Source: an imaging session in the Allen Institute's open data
# Two small groups of visual cortex neurons quieten together, then part ways when the film changes

A mouse watched films for 76 minutes while 2,410 neurons were recorded in one column of its primary visual cortex. Most of them did what visual neurons are expected to do: each responded at its own few moments of a film, and did so again whenever the film came round. Scattered among them were two small groups, together about 3% of the cells, whose activity also depended unusually strongly on the condition of the circuit.

Early in the session the cortex kept sliding into what looks like drowsiness, and both groups went quiet when it did. In one such spell the column largely lost track of the picture. Later, when a film that had looped for 27 minutes gave way to new footage, the two groups moved in opposite directions. One rose by 38% and the other fell by almost half, while gains and losses among the other cells cancelled out. The groups resemble two known classes of inhibitory neuron, although nothing in this recording identifies them.

## The circuit and the experiment

Signals from the eye reach the cortex through the thalamus, arrive mainly in layer 4 and pass up to layers 2 and 3. Above these lies layer 1, which holds a few inhibitory cells and many axons from distant parts of the brain. Several inhibitory classes help set how strongly the excitatory cells respond. Somatostatin (SST) cells inhibit their dendrites. Vasoactive intestinal peptide (VIP) cells, which are common near the surface and active during arousal, inhibit the SST cells.

The mouse was a four-month-old female from the Allen Institute's learning project, at the passive stage, with no task to perform. Excitatory and inhibitory neurons alike carried the calcium indicator jGCaMP8s, concentrated in the cell body. Eight planes, each 400 µm square, were imaged about 9.5 times a second. They ran from 38 µm deep, in layer 1, to 332 µm, probably the top of layer 4. "Activity" below means the rise of a cell's fluorescence above its recent baseline (ΔF/F).

The mouse saw 28 films once each over 26 minutes, then one 81-second film 20 times without a break, then 27 further films once each. Their content is unknown, and "new" means new to this session. Stray light from the screen showed that the pictures changed 2 seconds later than logged, and all times allow for this. The mouse mostly sat still on its wheel, with short bouts of shuffling back and forth. There is no record of the pupil or eyelids.

## 1. Two groups quieten when the cortex becomes synchronous

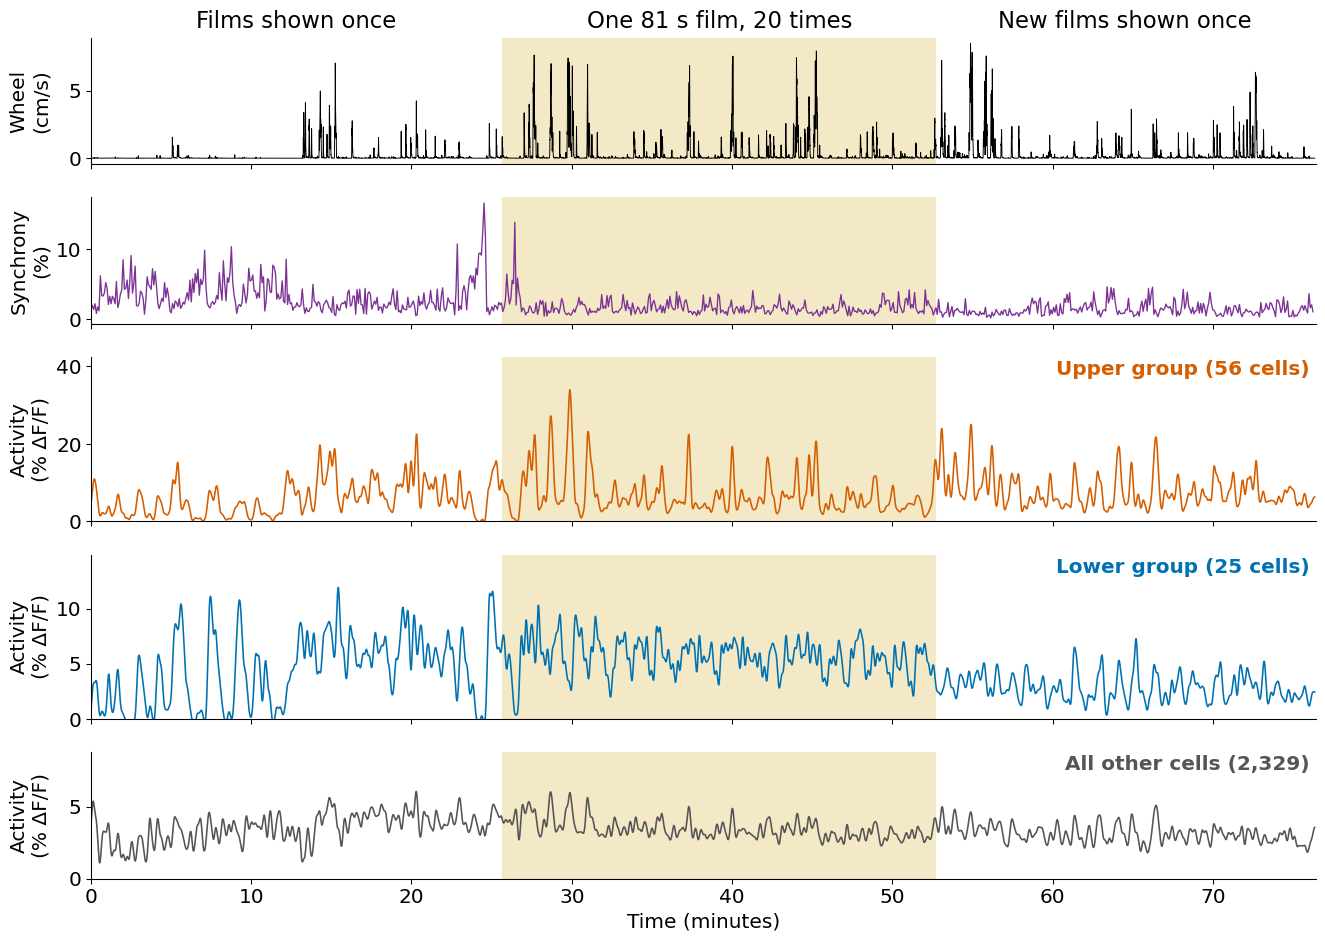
During the first 26 minutes, about 30 small sets of cells each rose and fell together. The two groups, each joining two such sets, were singled out with the whole session in view. The **upper group** has 56 cells, 47 of them no deeper than 215 µm. It makes up 13% of the cells in layer 1 and under 1% of those in the two deepest planes. The **lower group** has 25 cells, 21 of them at 215 µm or deeper. Compared with other cells at the same depth, upper-group cell bodies were 22% smaller in area and lower-group cell bodies 10% larger. In the last 24 minutes, pairs of cells correlated at 0.38 within the upper group and only 0.12 within the lower, against about 0.3 within the other sets and 0.03 among cells at large.

For the first 13 minutes the mouse hardly stirred, moving under 1% of the time compared with 12% afterwards. During this quiet opening the other 2,329 cells often fluctuated in unison. Synchrony, the share of their fast fluctuations that was common to all, counted as high when it exceeded 99% of the values in viewings 2 to 20 of the loop. It was high for 41% of the first 12 minutes, for 18% of the time from then until the loop, and for only 2% of the final block.

In these synchronous spells the lower group kept just 24% of the activity it had at other still moments, and the upper group kept 41%, both less than any other set. The remaining cells kept 84%. The lower group's activity tracked synchrony with a rank correlation of −0.65, about twice the largest value that arose when the two records were shifted in time.

The likely cause is a withdrawal of the brain's arousal signals. In other mice, acetylcholine and noradrenaline axons in cortex track changes of state even during quiet waking (Reimer and colleagues, 2016, PMC5105162). Cells that depend heavily on such input would be the first to stop. Unexpectedly, the spells were commonest at the start and deepest shortly before the loop, and the mouse seemed alert through most of the monotonous repetition.

## 2. For 16 seconds the column largely lost the film

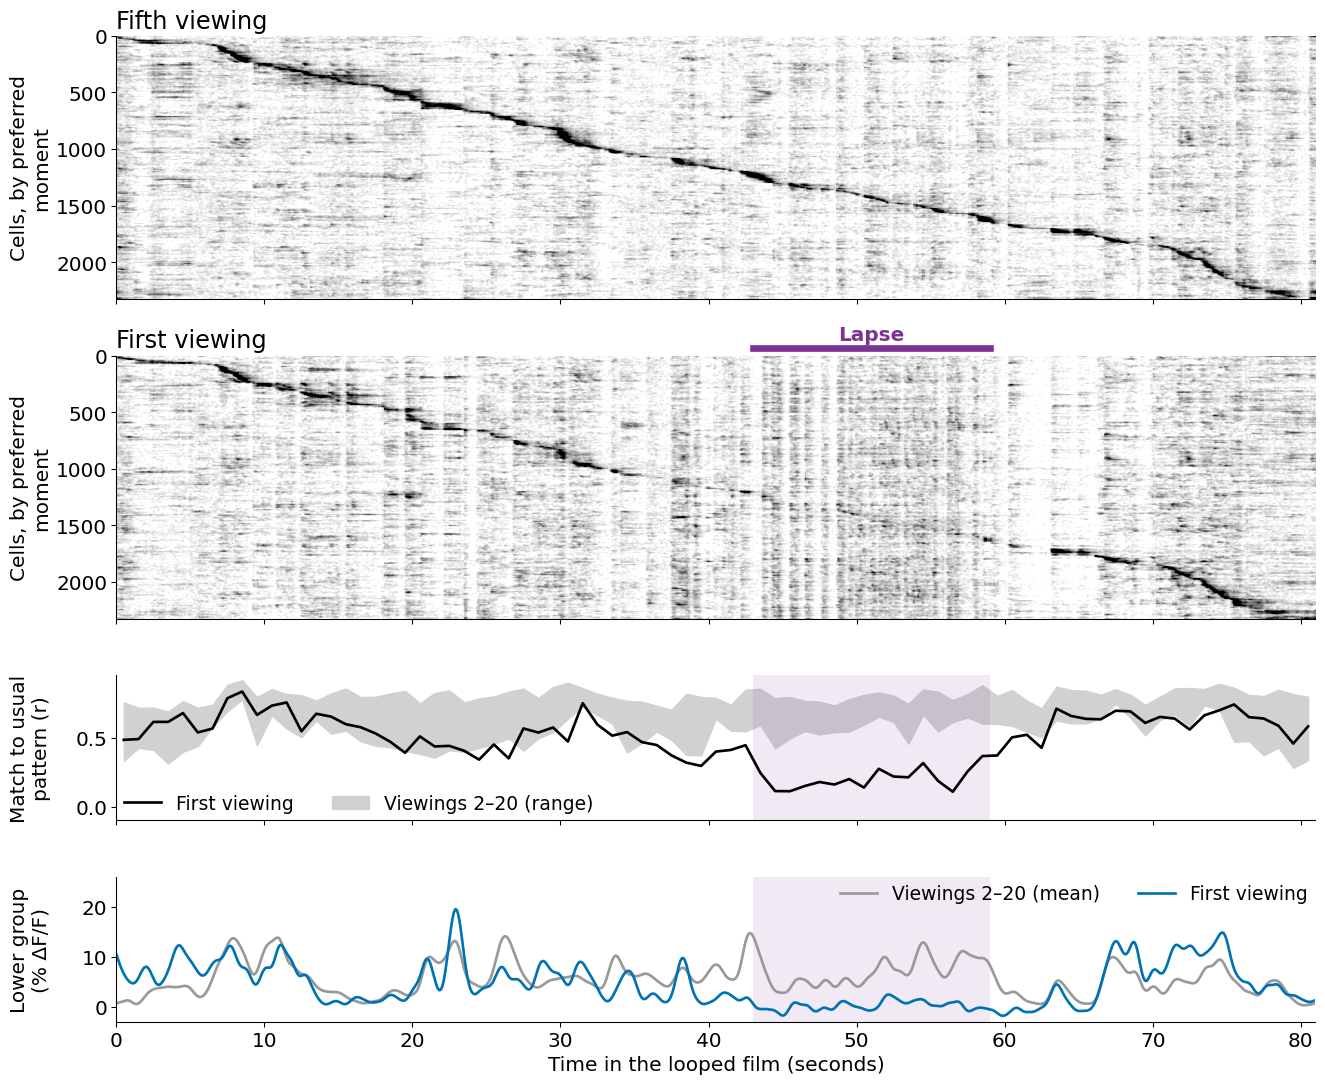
One synchronous spell happened to fall in the first viewing of the loop, so the same scenes can be compared with 19 later viewings. Normally activity passes from one set of cells to the next as the film unfolds, which draws the dark diagonal in the figure. In the first viewing the diagonal faded, and from 43 to 59 seconds it gave way to vertical stripes. These were waves of activity shared across the column, 15 of them in 16 seconds.

During this lapse the pattern across cells matched the usual pattern for those scenes with a correlation of 0.20. The later viewings scored between 0.65 and 0.77, and no later stretch of the same length fell below 0.50. The 411 cells that preferred those scenes gave a third of their usual response. Cells that preferred the start or end of the film gave 93% of theirs in that same viewing, so seeing the film for the first time does not explain the loss. The deepest planes were hit as hard as the shallow ones. A trace of the film survived, since 10 of the 16 seconds could still be identified from the population.

The cortex as a whole was not quiet. Its mean activity was about one and a half times that of later still viewings of the same scenes, partly because activity ran higher early in the loop. Yet both groups sank close to baseline, to roughly a quarter of their usual level or less. The wheel was motionless. About five seconds after the lapse ended, the normal pattern was back.

This looks like a brief approach to sleep, in which thalamus and cortex generate their own slow rhythm and pass on less from the eye. Closed eyelids could have contributed and cannot be ruled out. It is a single episode, but it shows that the amount of activity in visual cortex can be a poor guide to how much it is conveying.

## 3. The two groups part when new footage begins

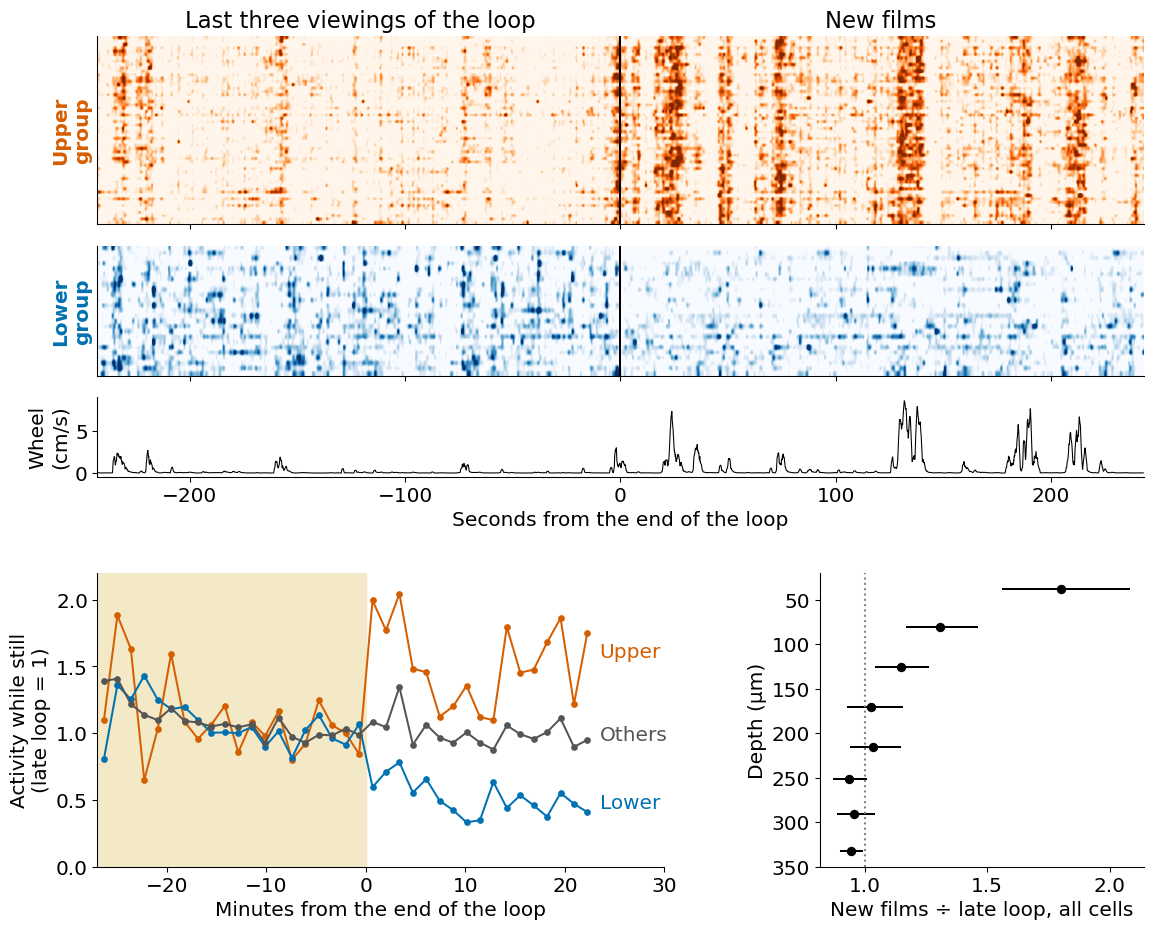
The comparison here is between the last ten viewings of the loop and the following 13.5 minutes of new films, counting only moments when the mouse was still.

The upper group rose to 1.38 times its late-loop level (95% interval 1.20 to 1.60), and 52 of its 56 cells increased. The lower group fell to 0.54 (0.45 to 0.63), and 24 of its 25 cells decreased. Its fall was a step at the change of film, plain in the first ten seconds. It also lasted: the group stayed below its late-loop level in all 17 following 81-second stretches.

All other cells together stayed at 0.99, but that average hides a good deal. More than a hundred of them shifted reliably by as much as the two groups, some up and some down, and the other sets ranged from about 0.6 to 1.7. The lower group's fall was the largest of any set, whereas the upper group's rise was not unique.

The net rise belonged to the top of the cortex. Taking all cells at each depth, activity rose 1.8-fold in layer 1, 1.3-fold at 81 µm and 1.15-fold at 126 µm, and changed little below that. Five of the 38 cells in layer 1 supplied most of the increase there.

Movement alone does not explain the split. Over the two periods the mouse moved equally often, 14% and 13% of the time, and the split also appeared during movement, with ratios of 1.22 and 0.56. Arousal may still contribute to the upper group's rise, which began with a shuffle just before the film changed and was largest in the four restless minutes that followed. The cortex did not return to its drowsy synchrony. The focal planes drifted less than 3 µm in the session, and removing all the background glow from surrounding tissue left the ratios unchanged.

One result argues against calling the lower group a familiarity detector. It had been just as active, at 1.19 times its late-loop level, during unfamiliar films in the 12 minutes before the loop, when the upper group was also high, at about 1.6. Nor did it build up as the loop was repeated. The lower group may register a change of context after long repetition, but a difference in content between the early and late films could also be responsible.

## 4. The other cells fade but keep their pattern

Across the loop, the remaining cells lost a quarter of their activity between the first three and last five viewings. Most of the fall was over by the fourth viewing. From the second viewing on, 16% of all cells weakened steadily, or about half as many counting only still moments. Only 0.5% strengthened steadily, which is the number expected by chance.

Which cells responded to which scene hardly changed. Leaving aside the first viewing, the population pattern correlated at 0.535 between consecutive viewings and 0.521 between viewings 20 minutes apart. Patterns from viewings 2 to 6 identified the exact second of the film in viewings 16 to 20 on 97% of occasions, where guessing would give about 1%.

Some of the fading may be optical. The cells' resting brightness fell by 13% across the loop and by about a quarter over the session. Allowing for this leaves a loss of about 20%, and only 10% after the first few viewings. The quick early fall resembles habituation to that particular film. Yet new films brought recovery mainly in the shallow planes and in the upper group, which had faded by 29%. For the deeper majority, general adaptation or a slow change of state would also fit.

## 5. Deeper cells follow the film more faithfully

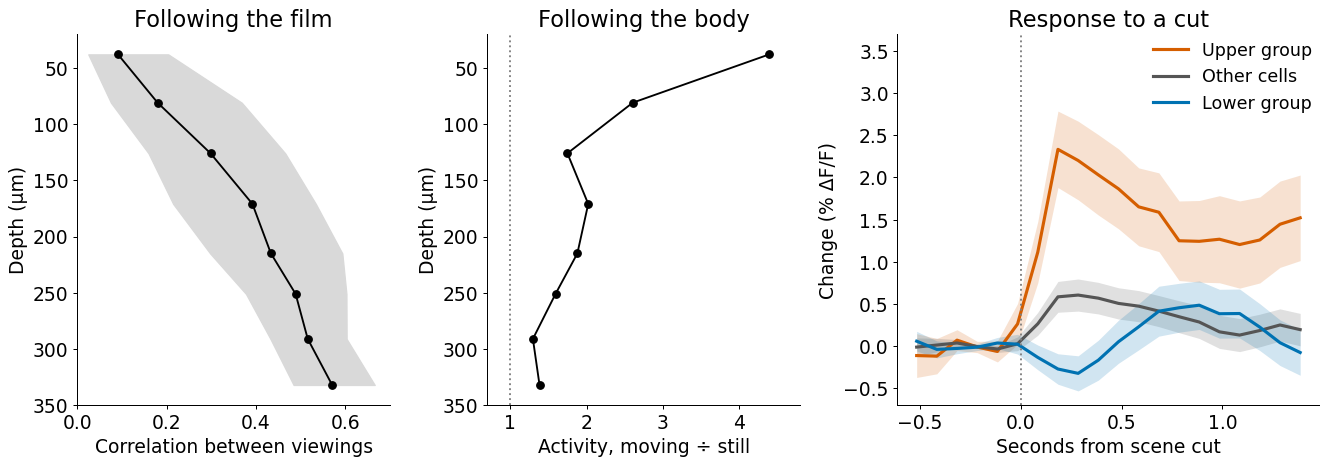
Nearly every cell, 99%, carried some repeatable signal about the loop, but its strength rose with every step in depth. The median correlation between two viewings was 0.09 in layer 1, 0.18 at 81 µm, 0.30 at 126 µm, 0.43 at 215 µm and 0.57 at 332 µm. A hundred cells at 81 µm identified the second of the film 65% of the time. A hundred at 332 µm managed 94%.

Deep cells also responded to more of the film. A typical reliable cell at 126 µm exceeded a quarter of its peak response for 5 of the 81 seconds, and one at 332 µm for about 15. Much of the gradient arises because many shallow cells responded weakly. Among cells with signals of similar size, it shrank to 0.47 at 126 µm against 0.61 at 332 µm. Background glow and stray screen light accounted for little of it.

Responses to gratings are known to grow from layer 2 down to layer 4 (O'Herron and colleagues, 2020, PMC7092962). The probable reason is that deep cells sit close to the thalamic input, while shallow cells need a particular combination of inputs before they fire.

## 6. Movement lifts every depth, and shallow cells most in proportion

For the same scenes, activity during movement was 4.4 times the still level in layer 1, 2.6 times at 81 µm and only 1.3 to 1.4 times in the two deepest planes. This gradient largely reflects how quiet shallow cells were at rest. Below layer 1, movement added a similar amount at every depth, 1.4 to 2.6% ΔF/F. Overall, 52% of cells were reliably more active during movement and 9% less active.

The upper group was the extreme case. All 56 cells increased, fivefold as a group, although the mouse seldom did more than shuffle. The lower group showed no net change, because 12 of its cells rose and 7 fell. It distinguished a drowsy cortex from an alert one far better than it distinguished sitting from moving. Movement disturbed the message about the film only slightly: the whole population identified the correct second 92% of the time during movement and 97% otherwise.

Signals about movement and arousal, probably carried by long-range axons, thus reach the whole imaged column. They stand out most near the surface, where the film drives cells least.

## 7. At a scene cut the upper group responds at once and the lower group waits

Stray screen light revealed 236 abrupt changes of brightness, probably mostly scene cuts, that occurred in the unrepeated films while the mouse was still. The upper group and the general population both reached half their peak about 0.1 seconds after a cut. The upper group's early response was roughly three times larger, 2 to 3% ΔF/F against 0.6 to 1%. These cells are therefore driven by vision as well as by movement.

The lower group took no part in that first burst. It stayed flat or dipped slightly, then rose weakly between about 0.5 and 1 second. The 55 joins between films showed the same order. The missing early response is the firmer result, since the late rise was close to the noise. The lower group was nonetheless well driven by the ongoing film, with a median correlation of 0.50 between viewings.

Such a delay would be expected of cells that need sustained input from their neighbours, or that are briefly inhibited by faster cells. Imaging at this speed cannot tell these apart.

## What the two groups might be

The best guess is that the upper group is rich in VIP cells and other superficial inhibitory neurons, and the lower group in SST cells. Small, shallow cell bodies and strong activation by movement suit the first identity. Larger, deeper cell bodies and slow responses suit the second. In other experiments, VIP cells were driven by novel images and suppressed by familiar ones (Garrett and colleagues, 2020, PMC7043888). Layer 4 SST cells were more active for a familiar grating than for a novel one (Hayden and colleagues, 2021, PMC8287992). The match is only partial, since familiarity there was built up over days, and here the lower group needed none to be active.

On this reading, arousal enables both classes, and a change in the visual world tips the balance towards VIP cells, which suppress SST cells and so release the dendrites of excitatory neurons.

The evidence for such a seesaw is mixed. In the loop, the two groups' fluctuations around their usual film responses were almost unrelated while the mouse was still. During movement they were opposed, with a correlation of about −0.5, whereas the lower group's neighbours rose and fell with the upper group. Yet movement did not suppress the lower group as a whole, in keeping with a report that locomotion can raise both VIP and SST activity (Pakan and colleagues, 2016, PMC5030095). And when the lower group halved, the other cells did not become more active on average, so there was no sign of a general release from inhibition in their cell bodies.

All of this rests on one mouse and one ending of one loop. It shows that a column whose mean activity looks the same before and after a change of film can hide large, opposite shifts among its cells, some lasting more than 20 minutes.

